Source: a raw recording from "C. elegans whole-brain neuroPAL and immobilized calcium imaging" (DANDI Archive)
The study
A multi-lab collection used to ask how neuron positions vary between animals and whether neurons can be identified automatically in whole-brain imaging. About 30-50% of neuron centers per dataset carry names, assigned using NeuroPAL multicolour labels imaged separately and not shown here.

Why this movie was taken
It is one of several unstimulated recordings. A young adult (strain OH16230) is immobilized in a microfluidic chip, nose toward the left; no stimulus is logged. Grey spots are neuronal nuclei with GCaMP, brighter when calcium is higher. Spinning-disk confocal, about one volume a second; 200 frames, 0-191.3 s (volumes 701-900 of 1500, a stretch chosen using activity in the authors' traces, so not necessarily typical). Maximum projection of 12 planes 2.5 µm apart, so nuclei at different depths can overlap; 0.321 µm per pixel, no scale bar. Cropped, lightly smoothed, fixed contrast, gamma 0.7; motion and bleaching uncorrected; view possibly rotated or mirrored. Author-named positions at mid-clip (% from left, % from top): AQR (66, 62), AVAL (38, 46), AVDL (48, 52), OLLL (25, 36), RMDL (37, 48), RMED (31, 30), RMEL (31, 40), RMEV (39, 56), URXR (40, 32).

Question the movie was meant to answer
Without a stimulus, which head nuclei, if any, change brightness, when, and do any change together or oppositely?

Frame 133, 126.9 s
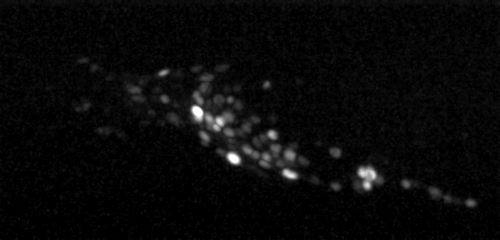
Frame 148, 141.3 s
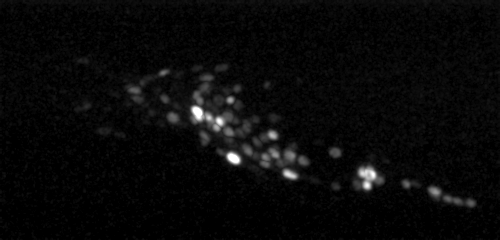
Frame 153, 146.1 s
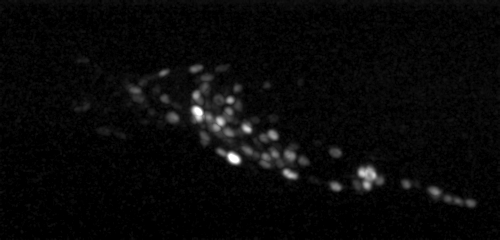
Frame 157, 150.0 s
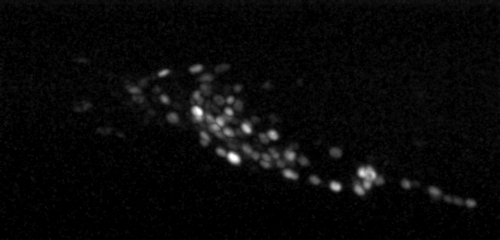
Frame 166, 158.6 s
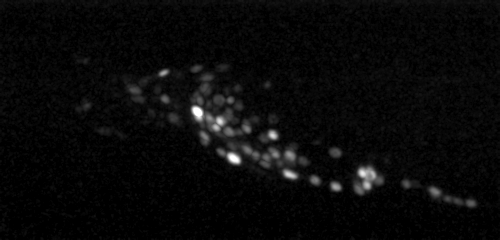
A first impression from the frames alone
Exit attempts come in graded depths, as if recruitment must pass successive stages. Frames: near 133-136 s the AVDL-assigned nucleus and dorsal members flare, the chain nuclei stay dim, RMEs keep falling and AVAL stays saturated, with only a slight dip in one ventral partner. Near 144-155 s the same early set returns, recruits both chain nuclei and the RMEs, and AVAL falls far before rebounding. The first exit, from about 9 s, recruits the same cells and completes. Inference: the network may not flip all-or-none on exit, and how far recruitment spreads may go with whether the state changes. Only one example of each depth is present, and the two failures may simply differ in duration.

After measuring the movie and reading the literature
Brain-state exits that fail reach different depths
Four immobilized worms each showed brain activity starting to leave the "reversal" state and falling back, and in three of the four failed exits that could be tested, neurons that are early in complete exits joined in most.

What cannot be tested comes first. The clip holds one shallow and one deep failed exit, AVA is clipped by the display, and nothing was perturbed. Why exits fail is therefore untested.

What is seen: the head alternates between a reversal-type state with bright AVA and an opposing state. At about 9 s it leaves reversal fully. At 132-138 s only 2 of 15 opposing nuclei flare, and the chain and RME nuclei do not follow. At 143-156 s 12 of 15 join, AVA falls far, and reversal returns. AVA did not hold steady in the shallow attempt: its unclipped edge dips about 15%, as do at least three partners.

Failed exits appear in all four animals. In 3 of 4 testable failed flares, from three animals, cells that are early in complete exits join most (rho -0.66, -0.84, -0.72). The cells were chosen without the event frames, and no non-event window matched these values. The fourth, the deep failure here, shows no significant gradient (-0.29), nor does a small dip in 13642 (-0.23). The shallow one weakens to p 0.07 at another threshold. Order inside failed exits is only weakly kept. The claim is thus about how much cells join, in these few events, not a proven sequence.

Are these stages? Interruption of a common course is my preferred reading, at about 55%. The deep failure matches the complete exit for its first 5 frames, with 4 then 7 of 15 cells in both, and its reversal-group decay is at the full rate (0.96). Yet a complete exit cut short predicts the failed ones only for some choices of end point, and decay is slower in the shallow exit and in two other animals. In the shallow exit the chain nucleus rose +4 where others gave +89 to +147. A gate could do this, but so could weak drive with a nonlinear indicator.

Does spread decide the outcome? All 5 failed flares recruit a smaller share than all 4 complete exits, which favours the first reader, but complete exits were scored for longer. At equal time the deep failure here recruits more than the complete exit (12 v 10 of 15), while failures in two other animals recruit fewer. This is open.

Projection through 12 planes can mix cells, though dropping close pairs changed little. Clips were picked for large shared changes, so failure rates cannot be estimated.

PMC7862714 already describes failed returns to forward and proposes initiating and stabilizing neurons. What may be new is the cell-by-cell latency relation. The record does not report it; the source paper could not be opened. All exits in the full unclipped recordings should be counted next.

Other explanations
1. Successive stages or a gate (about 20%).
For: two frames after lead onset chain nucleus (335,186) had risen +100, +89, +147 in E1, E3, E4 but +4 in E2; E4 shows chain recruitment at a lead rise similar to E2's maximum, +81 v +94. Latency retains a relation after allowing for truncation in 13643 (partial rank correlation -0.67).
Against: 1 shallow event in this animal; latencies form a gradient.

2. Spread of recruitment decides completion (about 15%).
For: all 5 failed flares recruit less overall (2/15, 12/15, 16/23, 13/18, 9/19) than the 4 complete exits (13/15, 22/23, 22/23, 17/18), though complete exits were scored over longer windows. At +8 frames failures are lower in 13643 (16 v 19 and 22 of 23) and 13642 (12 v 16 of 18).
Against: E3 recruits 12 v E1's 10 of 15 at +8 frames and still reverts. Spread may be a result of lasting longer.

3. Nonlinear indicator hides weak activation of late cells (about 40% as a contributor). Cannot be tested on clipped projections.

4. Motion, focus or overlap artefact (<3% for the events). Opposite signs in neighbours, registration, repeats in 4 animals; gradient survives dropping close pairs. Overlap in depth can still mix single cells.

5. AVDL name wrong or belonging to a neighbour (about 65%). The nucleus opposes AVA (r -0.81) and lies 7 px from the label; AVD usually goes with reversals (established knowledge).

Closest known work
PMC7862714 (passages read). Nearest. Spontaneous 'reversal bouts' in immobilized worms start in reversal, enter forward, fail and return several times; explained as a destabilized forward state, with a prediction that initiating and stabilizing neurons differ. Same: incomplete exits and the idea that only some cells engage. Different, and what is left here: a cell-by-cell relation between latency in complete exits and participation in failed ones, absent from the passages read.

PMC7014571 (passages read). Command states in immobilized worms reach motor neurons; SMD promotes reversal termination. No graded failed exits seen.

PMC6624016 (passages read). Stereotyped activity loops, stochastic where loops meet. No failed-exit recruitment seen.

PMC12768384 (passages read). Model of irregular forward/reversal switching with partial synchronization. No failed exits seen.

PMC13661047 (one passage read). AVA and RME as opposed bistable clusters.

PMC8570696 (passages read). RIM stabilizes both motor states; different question.

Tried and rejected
- First event windows let E2 run into E3; bounded windows used afterwards. In a check a rise at frame 13 of 13643 gave rho 0.08; it starts outside the reversal state, so it is not counted as an exit.
- Clipped AVA could not show E2; replaced by unclipped edge pixels.
- A check stopped on the 13642 dip near frame 72. A check now includes it: not significant.
- My earlier statement that truncation explains most of the gradation was too strong; it depends on where the exit is taken to end.
- My earlier 5% for 'spread decides completion' was too low once failed and complete exits were counted side by side; raised to 15%.
- Indicator decay alone: fits E3, not E2.
- Equal-time spread was compared for all exits: one deep failure matches or exceeds, two fall below, complete exits of the same animal.

